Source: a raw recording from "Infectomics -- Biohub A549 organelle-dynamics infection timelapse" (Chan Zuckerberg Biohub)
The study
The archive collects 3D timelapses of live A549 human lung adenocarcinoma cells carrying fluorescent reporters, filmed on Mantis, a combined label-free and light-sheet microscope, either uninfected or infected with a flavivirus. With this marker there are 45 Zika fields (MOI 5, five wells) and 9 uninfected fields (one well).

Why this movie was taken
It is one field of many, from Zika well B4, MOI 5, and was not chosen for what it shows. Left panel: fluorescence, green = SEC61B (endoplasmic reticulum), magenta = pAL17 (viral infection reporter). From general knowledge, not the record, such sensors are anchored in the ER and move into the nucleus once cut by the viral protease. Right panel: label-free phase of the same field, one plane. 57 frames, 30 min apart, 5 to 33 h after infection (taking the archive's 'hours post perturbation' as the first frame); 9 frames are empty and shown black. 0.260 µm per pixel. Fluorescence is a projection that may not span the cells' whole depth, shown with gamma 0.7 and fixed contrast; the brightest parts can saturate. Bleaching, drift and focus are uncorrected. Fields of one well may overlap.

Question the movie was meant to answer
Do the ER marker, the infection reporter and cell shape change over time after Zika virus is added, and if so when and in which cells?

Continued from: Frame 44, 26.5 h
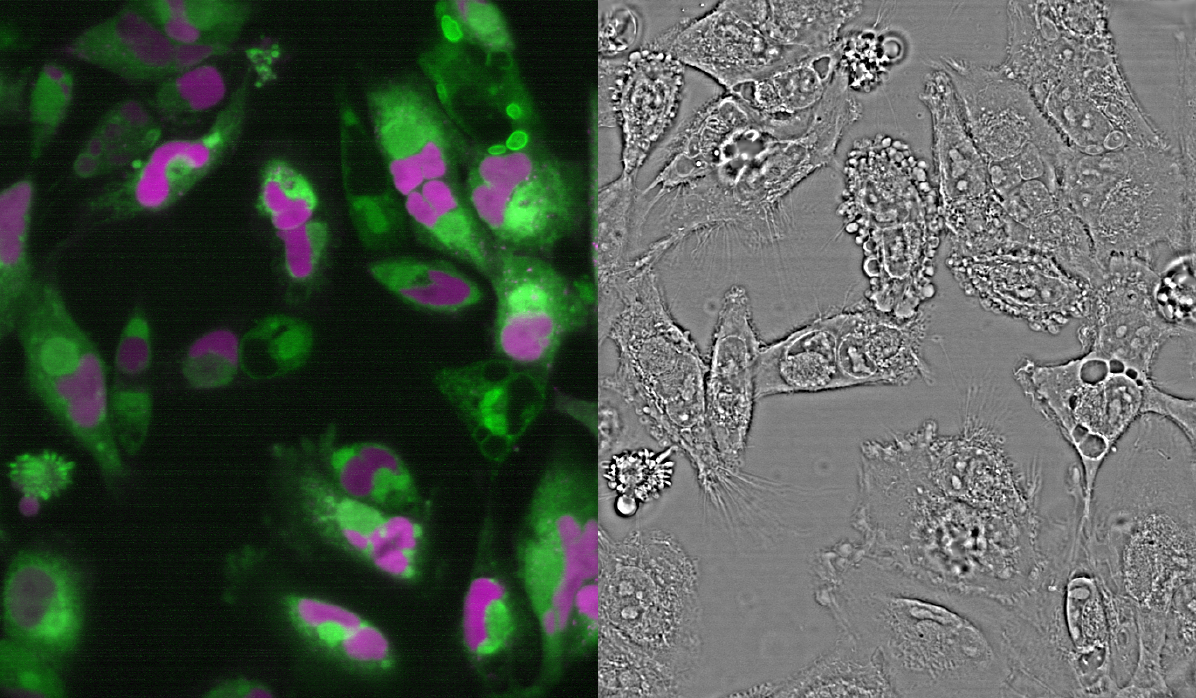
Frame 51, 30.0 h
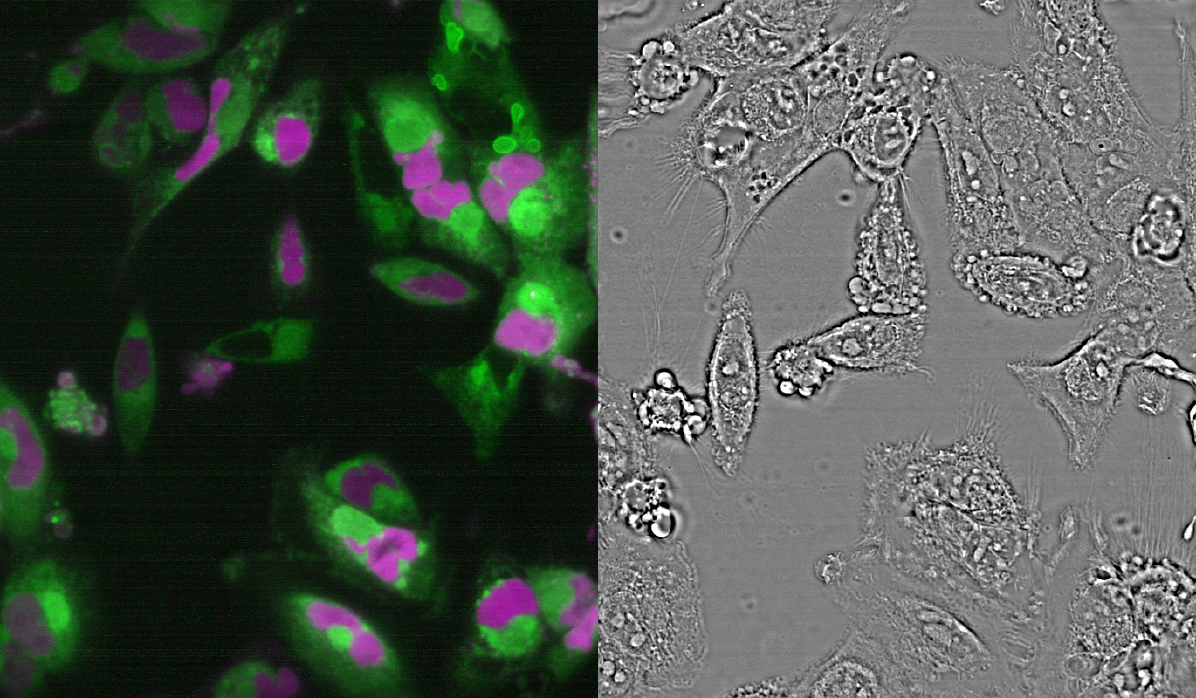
Death continues, with two more cells collapsing after 28.0 h. The large left cell, a rounded ER mass against its nucleus, is spread and intact at 28.0 h but by 29.0 h is a cluster of blebs, leaving SEC61B fragments and small pAL17-containing bodies. The small central cell with ER packed against its nucleus shrinks at 28.0 h and is reduced to blebs over the next hours. Both fit apoptosis, probably from Zika: their nuclei had held several times the cytoplasmic pAL17 since about 10–12 h, so protease activity preceded collapse by roughly 16–19 h, far longer than in the cell lost at 21 h. The delay from cleavage to death therefore varies widely. The large lower-right cell contracts and blebs by 30.0 h, its fate open. The late-reporting pair at the right stays spread, with ratios now above 8 and rounded ER masses.

Blebbing alone still does not predict death: the contracted pair separates by 29.0 h, both nuclei filled, the upper one smoothing from lobed to compact. The migrating cell's nucleus is drawn into a thin dumbbell along its ER mass without losing reporter, showing how far a nucleus can deform with its envelope apparently sealed.

The triangular pAL17-poor cell loses its vacuoles by 28.0 h and remains spread, which argues against the paraptosis-like process I suggested.

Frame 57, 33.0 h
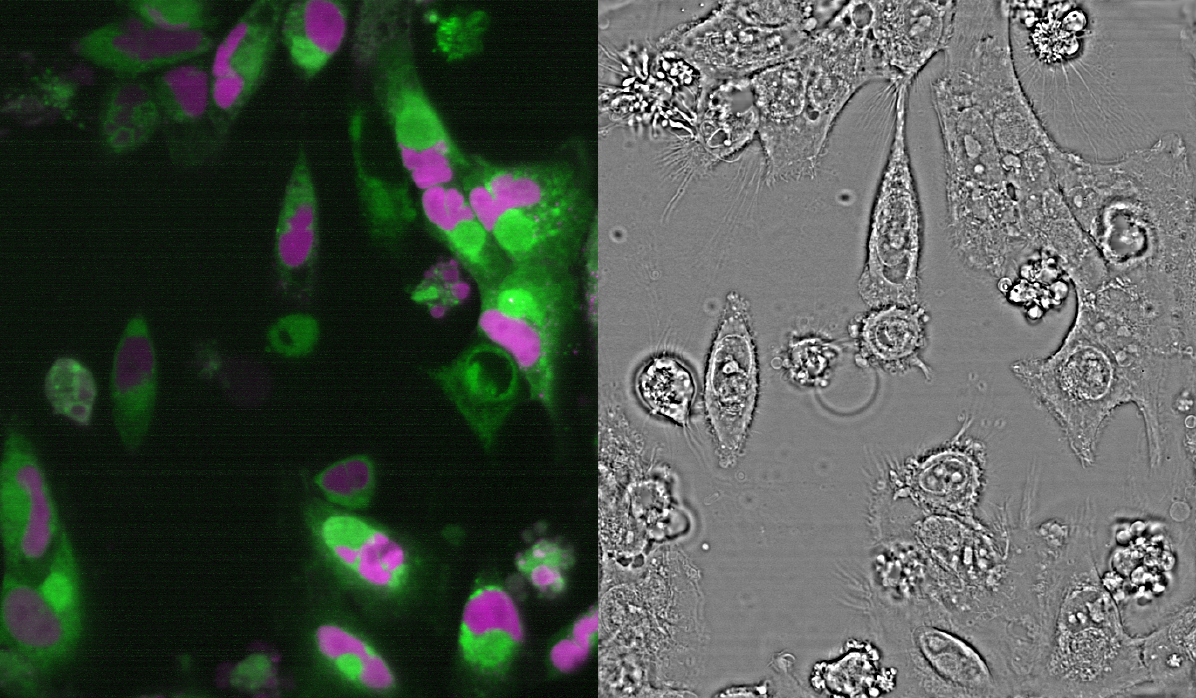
Death now reaches cells with very different ER and reporter states. The blebbing spindle-shaped cell below the upper-right group is intact at 31.0 h but a cluster of pAL17-containing bodies with SEC61B fragments by 31.5 h, fitting apoptosis. Its nucleus-to-cytoplasm ratio had risen from about 1 at 9.5 h to 8, where it had stayed for over 10 h. The pAL17-poor cell with hollow ER bodies keeps them through 32.0 h, then collapses by 32.5 h, so that ER change preceded death without proving its cause. Reporter-positive cells at the lower right and bottom edge also break into blebs.

The central corpse releases a balloon filled faintly with pAL17 but not SEC61B by 32.0 h, probably as its membrane fails in secondary necrosis. The adjacent pAL17-poor cell rounds by 33.0 h, from either stress or mitosis.

Others endure: the contracted slender cell smooths and lengthens, while the upper-right cells keep rounded ER masses against bright, deformed nuclei. Nuclear gain came first, ER compaction beside it and death hours later, in an order that fits Zika infection. Survivors with equally strong nuclear pAL17 show that protease activity does not set the moment of death.

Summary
Zika makes its proteins at the ER, so SEC61B shows the organelle the virus remodels, while pAL17 should enter the nucleus once cut by viral protease. At 5–8 h cells are spread, with reticular ER and pAL17 slightly weaker in nuclei than in cytoplasm, as in uninfected wells. From about 8.5 h nuclei gain pAL17 and cytoplasm empties: the median nucleus-to-cytoplasm ratio is 0.8–0.9 until 7 h, 1.3 at 9.5 h, 2.4 at 12 h, 4 at 15 h and about 6 by 19 h. Compact ER bodies appear at 9.5–10.5 h, and by 16 h many cells carry a dense ER mass against the nucleus.

Cells divide until about 18 h, including two whose pAL17 had already moved into the nucleus. From 21 h cells collapse into blebs, with further deaths at 24.5, 25.5, 29 and 31.5–32.5 h, while others survive to 33 h.

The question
Yes, all three change. In most tracked cells the ratio passes 2 between 10 and 15 h; in the right-edge daughters born at 18 h, and one left-edge cell, it does so only at 22–23 h. ER compacts over the same hours. Reversible blebbing starts about 12.5 h and collapse at 21 h. The reporter-positive cells that could be tracked before collapse all showed high nuclear pAL17 first; in five, the ratio had passed 2 about 8–19 h earlier, but long-lived neighbours did too. A second Zika well shows a similar rise. Two uninfected fields show no sustained rise (median 0.6–0.9 from 15 h), ER stays spread, and cells keep dividing to 33 h. Occasional blebbing, a few dead cells and lobed or kidney-shaped nuclei also occur there, so these alone do not mark infection. Onset in pAL17-poor cells cannot be read, and ratios depend on segmentation and cell overlap.

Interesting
1. Compact ER and nuclear pAL17 go together, and the late daughters gain both during 22–25.5 h. The mass could be a replication centre: Zika gathers ER clusters into perinuclear compartments (PMC10754076), and about 80% of infected A549 cells have one-sided replication vesicles by 24 h (PMC13288479). Fairly sure of the association, less of which comes first. Test: image every few minutes, stain for NS3, double-stranded RNA and Golgi, and add a protease inhibitor.

2. Nuclei bend into crescents and a thin dumbbell (30.0 h) while retaining soluble pAL17. A vimentin cage at the centrosome (PMC13288479) may push them. Reports differ on microtubules: clustering needed them in A549 (PMC13288479), but compartment movement did not in HeLa (PMC10754076). Sure of the deformation, unsure of the force. Test: image microtubules, vimentin and lamin, then depolymerise microtubules.

3. The right-edge lineage reports about 10 h late: its mother divided at 17.5–18 h with an uninfected-like ratio, then both daughters converted together. They may have been infected by neighbours' virus, or replication was slow. Sure of the delay, unsure of the reason. Test: block secondary entry with neutralising antibody after inoculation and track lineages with an independent viral RNA readout.

